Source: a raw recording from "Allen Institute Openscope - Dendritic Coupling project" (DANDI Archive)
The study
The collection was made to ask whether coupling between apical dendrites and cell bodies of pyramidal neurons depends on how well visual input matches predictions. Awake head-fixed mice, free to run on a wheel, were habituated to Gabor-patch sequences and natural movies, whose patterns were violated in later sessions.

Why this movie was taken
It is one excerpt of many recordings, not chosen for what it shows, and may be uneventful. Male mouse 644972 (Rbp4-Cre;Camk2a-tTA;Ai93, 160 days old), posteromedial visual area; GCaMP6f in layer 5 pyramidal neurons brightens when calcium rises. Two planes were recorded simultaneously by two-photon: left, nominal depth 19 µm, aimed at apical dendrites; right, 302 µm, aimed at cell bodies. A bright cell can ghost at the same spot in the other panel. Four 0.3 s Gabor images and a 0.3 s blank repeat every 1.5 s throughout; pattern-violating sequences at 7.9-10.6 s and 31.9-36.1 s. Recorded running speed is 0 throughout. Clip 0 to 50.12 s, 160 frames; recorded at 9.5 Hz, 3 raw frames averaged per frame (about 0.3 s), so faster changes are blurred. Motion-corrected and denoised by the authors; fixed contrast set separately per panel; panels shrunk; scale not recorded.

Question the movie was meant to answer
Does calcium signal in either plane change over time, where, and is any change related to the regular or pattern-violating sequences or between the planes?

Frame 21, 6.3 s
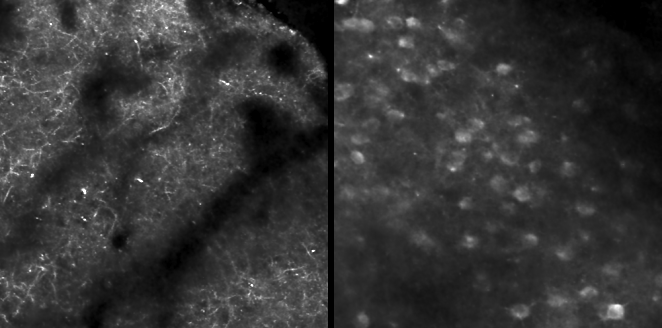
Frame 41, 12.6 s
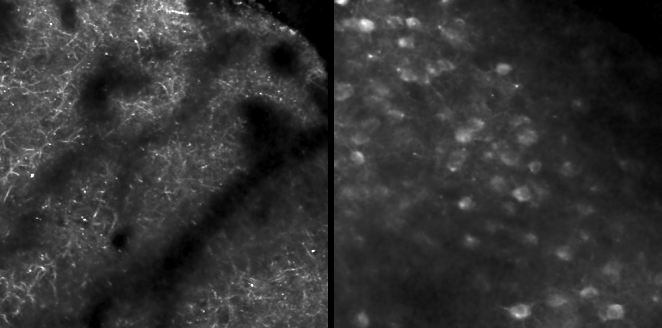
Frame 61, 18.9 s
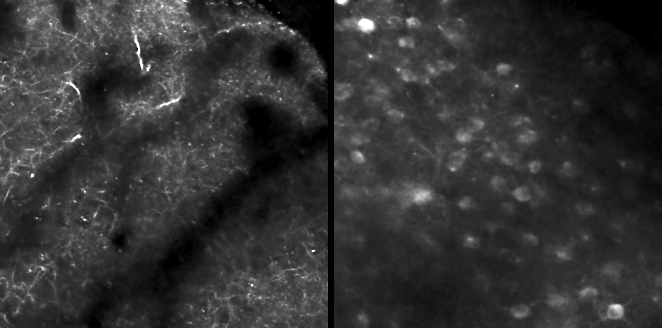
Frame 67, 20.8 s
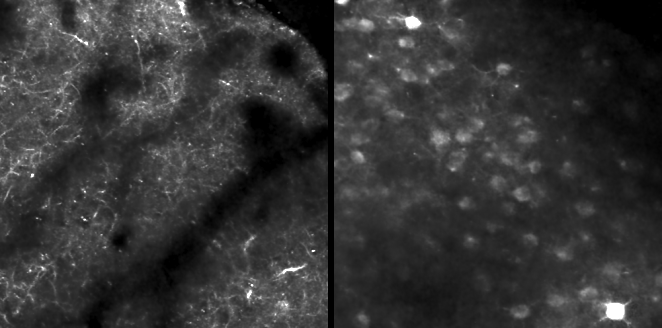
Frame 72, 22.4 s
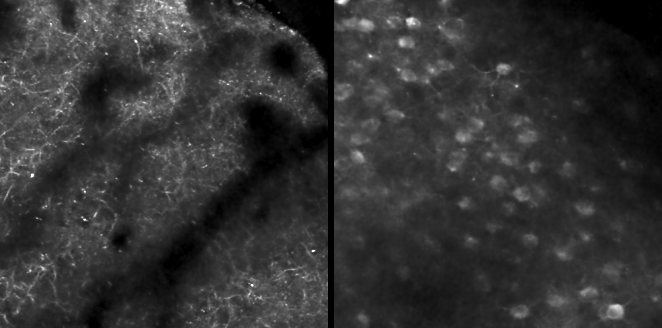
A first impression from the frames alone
Most candidate tufts are displaced from their somata toward the same side of the field. Seen: in the recurring pairs, most tuft segments lie further toward the upper edge of the panels than the soma that brightens with them. This holds for the lower-right bursting cell, the diffuse cells of 11.3, 18.6 and 33.4 s, and the cell that bursts at 24.0 and 38.1 s, which has little room above it. The notes treat each offset separately. Inference: apical dendrites may cross the imaging axis obliquely because the cortex is tilted or curved, giving an independent test of pairs. It could also explain orphan events: the fork at 22.7 s, low in the field, may have its parent outside the deep panel. Bias is real, because somata at the bottom edge can only have visible tufts above them. The pair listed at 0.6 and 9.8 s seems to go the other way.

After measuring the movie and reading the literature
Active tufts sit mostly to one side of somata
In one patch of one mouse's visual cortex, surface dendrites that light up together with a deeper cell body mostly lie to one side of it (20 of 21 cells pooled over three days), perhaps because the cells' main dendrites run obliquely to the microscope's axis, which was not seen directly.

What is missing comes first. The cause of this pattern would be settled by a z-stack or a traced trunk, and neither was available. A shape test within the deep plane found no lean, and the strictest border check, somata in the middle of the field, was 7 of 8 upward but not significant against shuffling (p=0.10).

A layer 5 pyramidal cell sends one trunk to the surface, where it branches into a tuft. If the microscope looks straight down the trunks, branches that flash with a cell body should scatter evenly around it. The first reader saw that they lie mostly toward the top of the picture, and warned about borders.

The observation holds in this field. In the main movie all 19 somata with close, strongly correlated segments had them above on average (22 of 25 and 6 of 7 at other thresholds), beyond what shuffled positions give. Comparing mirror-image areas around the same soma, 20 of 26 favour above. Pooled over three days, it is 20 of 21, displaced by a median 65 px. Both halves of the clip agree.

Many pairs are probably real cells. Pairs strongly correlated on two consecutive days, chosen without regard to direction, numbered 20 against 0.5 by chance, 19 of them upward, though from only five somata. The third session leans the same way but weakly (13 of 17, p=0.06) and its recurring pairs show no significant direction. A few downward pairs also recur. Of three other mice, one leans up, one mainly left, and one shows no clear lean, so no rule for the area or cell type is claimed.

The offset is unlikely to be a scanning error. Surface-vessel shadows on the deep plane fall within about 5 px of the vessels, and crosstalk could account for only about a tenth of that shadow. Averaging, shrinking and excerpting do not explain a direction; the authors' denoising could not be tested.

The best explanation, inferred rather than seen, is that the cortex here is inclined to the imaging axis, by roughly 15-20 degrees if the field is 400 µm wide. Lopsided tufts or bending trunks remain possible, and curvature is unsupported. The idea that the fork at 22.7 s has its parent below the frame is untested.

No paper from this dataset was found. The nearest opened, PMC6974354, imaged soma and tuft of layer 5 cells in V1; the passages read report no offset direction. That apical dendrites run toward the pia and that imaging axes are seldom exactly normal to it is established knowledge. What is new is a measurement for one field, useful mainly as a correction when matching tufts to somata.

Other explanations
1. Lopsided tufts or bending trunks with a vertical radial axis, about 15%. For: not excluded without a z-stack; offsets of segments measure tuft shape as well as trunk lean. Against: 20/21 somata share a side.

2. Sideways misregistration of the planes, about 5%. For: deep and surface shifts between days differed by (4,-6) px in rec_15984400. Against: vessel shadows, about 10% of which could be crosstalk, and no common direction across mice. A shift of a few px remains possible.

3. Field borders, about 3%. For: shuffles alone give 56% up, and 67% for central somata, where 7/8 is not significant (p=0.10). Against: mirror-matched test 20/26 and pooled shuffle.

4. Chance synchrony between different cells, about 2% for the population effect, though some individual pairs are probably false. Against: excess over time shifts and recurrence next day.

5. Crosstalk gives zero offset, so cannot make the bias; strong in rec_15984400 (flash slope 0.37).

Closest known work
Nearest: PMC6974354 (Francioni et al. 2019), passages opened. Same: layer 5 soma, trunk and tuft imaged semi-simultaneously in mouse visual cortex, strongly coupled. Differs: V1, and the passages found give no population offset direction or tilt. What is left as new is only the measured one-sided offset in this field, recovered from activity.

PMC10192216, passages opened: same institute and cell class, 400 µm/512 px field on a different microscope, window compresses cortex; compartments in separate mice.

PMC10860604, passages opened: says simultaneous multiplane imaging is needed; no pairing.

PMC11677229, passages opened: layer 5 tufts segmented in volumes; no soma-tuft offset in the passages read.

PMC13646102, PMC5440592, not opened, search text only: dendrite bundles; apical dendrites run toward the pia.

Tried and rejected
- In-plane asymmetry around somata: no consistent bias; may be too weak a test.
- Curvature from position dependence: not supported.
- Peak of the offset map per session: bootstrap intervals too wide.
- Median dy over all pairs: no difference from shuffle.
- My earlier statement that downward pairs never recur was too broad: the one downward pair and two far pairs from the main movie failed next day, but downward pairs from rec_15984449 partly recurred.
- Orphan fork at 22.7 s, (39,272): best deep match a faint spot at (69,270), r=0.52. The vector would put a parent below the panel; untested.
- Shadow correlation is lower with edges trimmed (0.28 v 0.35).
- Processing: 3-frame averaging merges nearby events but applies equally to the time-shift null; shrinking cannot create a direction; both halves of the excerpt agree. The authors' denoising and motion correction could not be tested, raw data being unavailable. Display may be rotated or mirrored, so 'up' has no anatomical name.
- A check returned no output; rerun as checks.

